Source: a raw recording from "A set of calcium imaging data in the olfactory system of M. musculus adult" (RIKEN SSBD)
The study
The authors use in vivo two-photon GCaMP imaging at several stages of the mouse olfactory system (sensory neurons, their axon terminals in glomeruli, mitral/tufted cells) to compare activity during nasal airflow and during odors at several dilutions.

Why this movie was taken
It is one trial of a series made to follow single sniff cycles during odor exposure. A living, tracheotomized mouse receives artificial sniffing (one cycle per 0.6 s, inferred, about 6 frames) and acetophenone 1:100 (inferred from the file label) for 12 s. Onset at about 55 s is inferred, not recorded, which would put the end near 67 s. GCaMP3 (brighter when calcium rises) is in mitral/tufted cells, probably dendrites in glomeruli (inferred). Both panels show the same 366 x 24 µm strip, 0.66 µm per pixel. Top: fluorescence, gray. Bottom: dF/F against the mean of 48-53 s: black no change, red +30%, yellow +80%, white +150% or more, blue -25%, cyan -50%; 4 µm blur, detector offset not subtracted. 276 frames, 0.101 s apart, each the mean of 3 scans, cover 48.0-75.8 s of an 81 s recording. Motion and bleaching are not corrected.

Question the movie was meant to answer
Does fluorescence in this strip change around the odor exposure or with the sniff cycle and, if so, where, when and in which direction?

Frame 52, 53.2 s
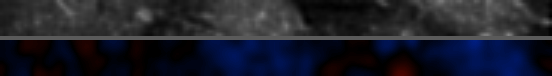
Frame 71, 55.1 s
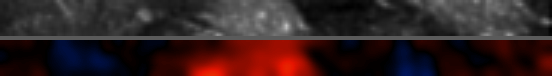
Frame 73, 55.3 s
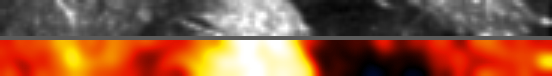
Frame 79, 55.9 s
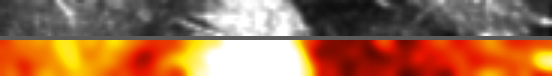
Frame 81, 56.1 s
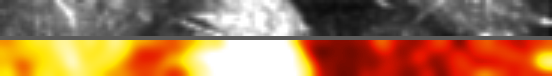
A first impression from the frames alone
Suppression seems to erase spontaneous bursting, and is deepest near the dendrites that burst before the odor. Seen: before odor this tuft swings irregularly, with a hot focus at 53.6 s. Between about 61 and 73 s it is nearly uniform and flat, its bright puncta fade in the plain fluorescence, and the dip is deepest in roughly the same central region. A narrow spot there brightens first at 74.2 s and again near 75.4 s. Inference: much of the tuft's baseline brightness may be calcium from spontaneous bursting, so part of the negative dF/F may mean silenced bursts instead of active inhibition below a quiet rest. The bursting cell would then be the first to restart.

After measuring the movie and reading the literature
Odor silences a glomerulus's restless background activity
In 4 of 4 repeat trials on one olfactory-bulb glomerulus, a strong odor response is followed by about 12 s in which its irregular background calcium activity nearly disappears and its brightness drops below every pre-odor lull, after which the same small group of spots recovers far more than its neighbours.

Two tests came out against the first reading. The suppressed level lies far below every pre-odor trough (4 of 4 trials, 10-17 SDs), and the same spot is strictly first to restart in only 2 of 4. What cause silences the tuft cannot be tested here.

Mitral and tufted cells fire without odor (median 19 Hz in awake mice, lower under anesthesia; PMC4672005), so their calcium signal has room to fall. Before odor this tuft swings irregularly (0.3-0.7 Hz) while the glomerulus at right follows the 1.67 Hz sniff. The swings are tuft-wide (84% of variance in one mode); the 53.6 s focus is simply the brightest part. After the large transient, fluorescence falls 34-42% by the post-odor window (gray scale; offset uncertain) and its SD falls 5-11 fold, close to frame noise, in 4 of 4 trials. Motion, clipping and duplicated frames do not explain it.

Is it lost bursting? The dip map mostly follows brightness (r 0.90-0.93). Burst weight taken from other trials predicts it beyond brightness (partial r 0.67, 0.58, 0.22, 0.58), but the right glomerulus shows a similar link in three of four. Visible swings supply 30-56% of the dip. Slow indicator decay could hide the rest: a bursts-only simulation reproduces CV and minimum, but so does one with 40-50% steady activity, and the autocorrelation of trial 7, and marginally trial 9, is too short for a 0.5 s decay. Ongoing activity is largely lost; the bursts' share is undetermined.

'Silenced bursts instead of inhibition' is a false choice. The nearest paper opened, PMC8059884, found M/T suppression usually accompanied by reduced glutamate, pointing to lost drive; untested here.

Recovery is the freshest part. By 74-75.8 s the spot regains 0.46-0.57 of its pre-odor excess, flanks 0.06-0.23, edge 0.19-0.39. A location chosen from three trials ranks at the 93rd-96th percentile in the fourth, 4 of 4, and a 0.3 px motion null gives at most 0.02. The spot was neither relatively more bursty nor leading before odor, so 'the bursting cell restarts first' is not supported; fixed dendritic subsets that recover more are. Whether each is one cell is untested.

All counts are trials of one glomerulus. The source paper was not found. Suppression as lost ongoing activity is known; this is a clear case of it, with stereotyped uneven recovery as the part I did not find in print. Needed: blanks, longer recordings, other fields, glutamate imaging.

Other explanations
R1. Dip is only a scaled copy of brightness (shading, focus, bleaching, absorption), 5%. For: brightness alone gives r 0.90-0.93. Against: left glomerulus falls only 1-8%, registration stable, fluctuations vanish, signal recovers. A small blood-flow contribution is not excluded.
R2. Loss mainly of steady activity between bursts, about 40%. For: 44-70% of the dip lies below troughs, a mixed model fits as well, short autocorrelation in trials 7 and 9. Against: burst map predicts the dip beyond brightness. Not separable without the indicator's decay time.
R3. Intrinsic after-effect or depolarization block following the large response, open. For: the dip follows the saturating transient and outlasts odor by about 6 s. Against: block alone would be expected to keep calcium high (inference); the right glomerulus also dips 25-29% after odor after a different response.
R4. Reduced presynaptic drive versus postsynaptic inhibition, open. PMC8059884 favours reduced glutamate in most suppressed glomeruli; no test possible here.
R5. Spot recovery is post-hoc choice, brightness or motion. Largely rejected: leave-one-trial-out selection holds in 4 of 4; a 0.3 px shift produces at most 0.02 apparent recovery; recovery is normalised to local pre-odor excess. Its being first is partly threshold dependent and holds in 2 of 4.

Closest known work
Nearest: PMC8059884 (opened), dual glutamate/calcium imaging of M/T glomeruli. Same: suppressive calcium responses and spontaneous transients; suppression usually accompanied by glutamate below baseline and read as reduced drive. Different: no pixelwise burst-versus-dip test or restart map in the passages read. What is left as new: the joint loss of variance and mean within one tuft, and its repeatable uneven recovery.
PMC3166066 (opened): rat bulb units keep firing after nerve block; cites external tufted bursting and synchronous population bursts. Same: intrinsic baseline that could be silenced. Different: electrophysiology, no odor suppression map.
PMC4672005 (opened): awake M/T baseline median 19 Hz, 26% of response sets initially inhibitory. Single-unit spikes, no calcium floor; states that anesthetized rates are lower.
PMC5890244 (opened): sister M/T cells of one glomerulus differ in odor responses; no staggered recovery in the passages read.
PMC11908152 (opened): M/T glomerular suppression grows with concentration; no baseline-variance test in the passages read.
PMC4219419 (opened): GCaMP3 odor maps; methods relevance only.
PMC8982644 (not opened, abstract): mitral cells fire in bursts with silent periods.

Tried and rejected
Could averaging, excerpting or display have made it? Each frame averages 3 scans (0.1 s): this smooths fast events and can only raise troughs slightly; it cannot make a sustained 12 s dip. Indicator decay also raises troughs, so bursts cannot be separated from steady firing. The excerpt ends at 75.8 s, so full recovery is unseen and 'first' is judged on under 3 s. The baseline is a short 7 s of irregular activity, so lower troughs may have been missed. The strip is one optical section with no depth check. Clipping affects only the transient, outside the windows used. The dF/F panel (-21 to -27%) and gray scale (-33 to -41%) differ by an offset of about 0.12 gray units: absolute depth is uncertain, trough comparisons are not.
Motion: pre versus late shift at most 0.25 px within a trial; simulated 0.3 px shift gives at most 0.02. Duplicates: none.
Sniff-locking of tuft swings: not the dominant rhythm.
Late-odor excitation as predictor: partial r -0.02 to 0.30.
Against tuft-specificity: right glomerulus partial r 0.44, 0.44, -0.04, 0.40.
Extra-bursty or leading spot before odor: rejected.
Against a single restart spot: early-window (73-74.3 s) maximum lies at the tuft's left margin in trials 8, 9, 10, where the small denominator makes it unreliable; first threshold crossings in trials 9 and 10 were elsewhere; trial 8's highest recovery was at the edge (0.47 against 0.46).

